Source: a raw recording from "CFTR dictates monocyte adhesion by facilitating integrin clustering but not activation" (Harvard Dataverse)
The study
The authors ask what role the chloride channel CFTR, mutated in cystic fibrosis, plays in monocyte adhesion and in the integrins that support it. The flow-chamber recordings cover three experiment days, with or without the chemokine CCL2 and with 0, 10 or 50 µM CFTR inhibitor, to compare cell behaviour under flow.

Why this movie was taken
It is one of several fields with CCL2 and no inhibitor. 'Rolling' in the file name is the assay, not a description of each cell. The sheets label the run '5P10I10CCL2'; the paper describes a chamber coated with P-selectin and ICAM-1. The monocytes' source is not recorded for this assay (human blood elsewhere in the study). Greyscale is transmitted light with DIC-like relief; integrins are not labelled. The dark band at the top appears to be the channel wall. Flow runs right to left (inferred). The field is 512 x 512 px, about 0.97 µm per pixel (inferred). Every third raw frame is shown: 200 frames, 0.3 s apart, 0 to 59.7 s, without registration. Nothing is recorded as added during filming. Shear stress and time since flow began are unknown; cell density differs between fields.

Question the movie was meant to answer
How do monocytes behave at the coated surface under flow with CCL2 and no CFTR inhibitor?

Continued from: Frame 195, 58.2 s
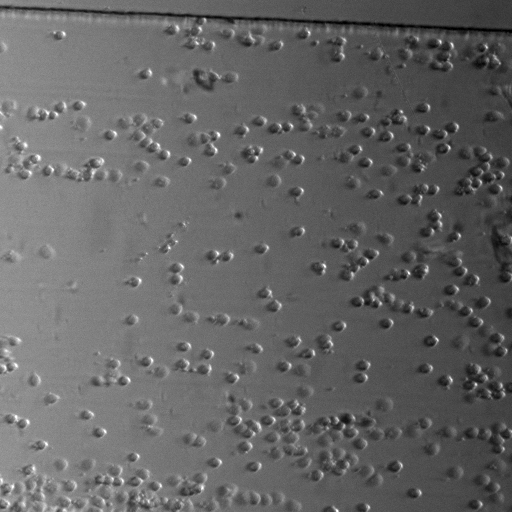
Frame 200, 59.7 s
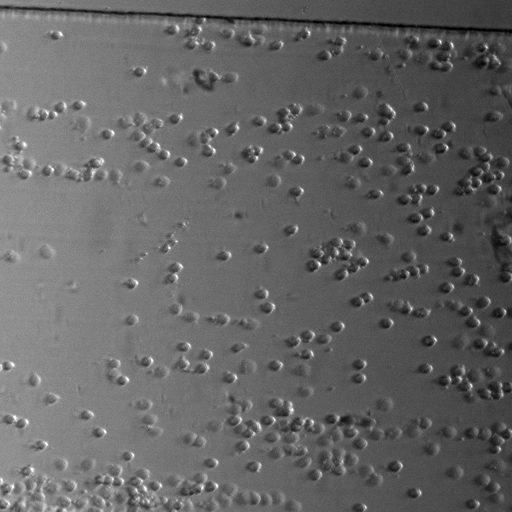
Even a fast aggregate can apparently be stopped at once. A streak of blurred monocytes seen upstream of the mid-field group at 58.2 s has probably packed against it by 58.5 s, about 90 µm on, implying some 300 µm/s. The enlarged cluster then holds, its leading cell creeping at about 4 µm/s. This qualifies my earlier contrast between braked clusters and fast, uncaptured ones. Several P-selectin-bound cells probably share the impact, although obstruction would look similar.

Release continues alongside. Just below, several cells leave a knot by 58.5 s, exposing part of a chain, and one mid-field single cell disappears by 59.4 s while its partner stays. Near the wall, another group creeps off a pale anchor.

The recording thus ends with most monocytes held: roughly seven in ten of those that can be followed are stationary, round or pale, and over half have kept their place throughout. The rest roll, mostly at 1–5 µm/s, or travel in clusters that are caught and released. Three single rollers that stopped at about 38–46 s have stayed put for 14–21 s, so lasting arrest also begins during the recording, still without obvious spreading. CCL2 has not arrested every cell; what CFTR or CCL2 contributes requires the comparison fields.

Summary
Monocytes meet a reduced inflamed-vessel surface. P-selectin probably supports rolling through short-lived PSGL-1 bonds, while activated integrin binding ICAM-1 could hold cells firmly. Three behaviours coexist from 0 to 59.7 s. The majority are held: about 70–80% of the 255–310 cells that can be followed are stationary at any moment, and roughly 150–170, round or pale and flatter-looking, never shift. About 40–65 single cells roll at 1–7 µm/s, with a median near 2 µm/s. Aggregates arrive with the flow and are caught, packed, stretched and released.

Clusters stop and surge throughout. One jumps about 30 µm at 7.8–8.1 s and halts against a held pair; later groups surge at 30–100 µm/s or more and stop again, often at attached cells or slow rollers and sometimes on apparently bare coating (33–40 s). A chain's leading cell is pushed to about 20 µm/s under load at 46.5–47.7 s and returns to about 3 µm/s when the load leaves. A probable impact near 300 µm/s is absorbed at 58.5 s. Shared bonds failing together would explain these cycles, though obstruction also contributes.

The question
With CCL2 and no inhibitor, most monocytes in this field are firmly held, a smaller group rolls slowly, and clusters undergo temporary capture. Successive positions from 0.0 to 7.5 s separate creeping from fixed cells, and comparing 0.0 with 59.7 s shows round and pale cells keeping their places. Most held cells were in place from the start, but rolling does convert to lasting arrest: single rollers stop at about 38, 45 and 46 s, with no cell blocking them, and stay to the end. A halt of several seconds is not proof, since one of these cells had already paused for about 8 s and moved on.

In sibling fields from the same day, measured the same way, two with CCL2 had about 87–94% of cells stationary. Two without CCL2 had about 60–65% and, at its two later time points (34–50 s), about 20%. This fits CCL2 promoting arrest, but the fields vary in density and position, and four or five fields are no test. Arrest without CCL2 is expected too, because immobilized P-selectin alone can activate neutrophil β2 integrin near the bound PSGL-1 within a second (PMC9692129). Rotation and integrin state are not visible, and CFTR's role cannot be judged without inhibitor fields.

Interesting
1. Pale attached cells outlast the cells they brake (25.2, 35.1, 54.9 s). They may be spread monocytes that recruit others. Their persistence is clear; spreading and active recruitment are moderately likely. Image the contact zone by interference reflection, and block PSGL-1 or L-selectin, using inert beads of similar size to test obstruction.

2. Clusters stall, then release almost together and rebind downstream (29.4–33.6, 47.4–51.6 s). This could mean load sharing followed by cascading bond failure. The motion is certain, the mechanism a guess. Vary P-selectin density and shear stress, and compare release times for singles and clusters of known size.

3. Rollers stop abruptly on coating that others cross (38–46 s) and show no obvious spreading within 14–21 s. Local CCL2 or ICAM-1 patches, or each cell's own integrin activation, could decide where. The arrests are clear, the cause unknown. Block LFA-1 or CCR2, image an activated-β2-integrin reporter antibody, and map stopping places over longer recordings. Small particles stuck to the surface, present from 0.0 s, also delayed one roller for about 3 s (12–15 s), so staining for CD41 would show whether platelets act as extra brakes.

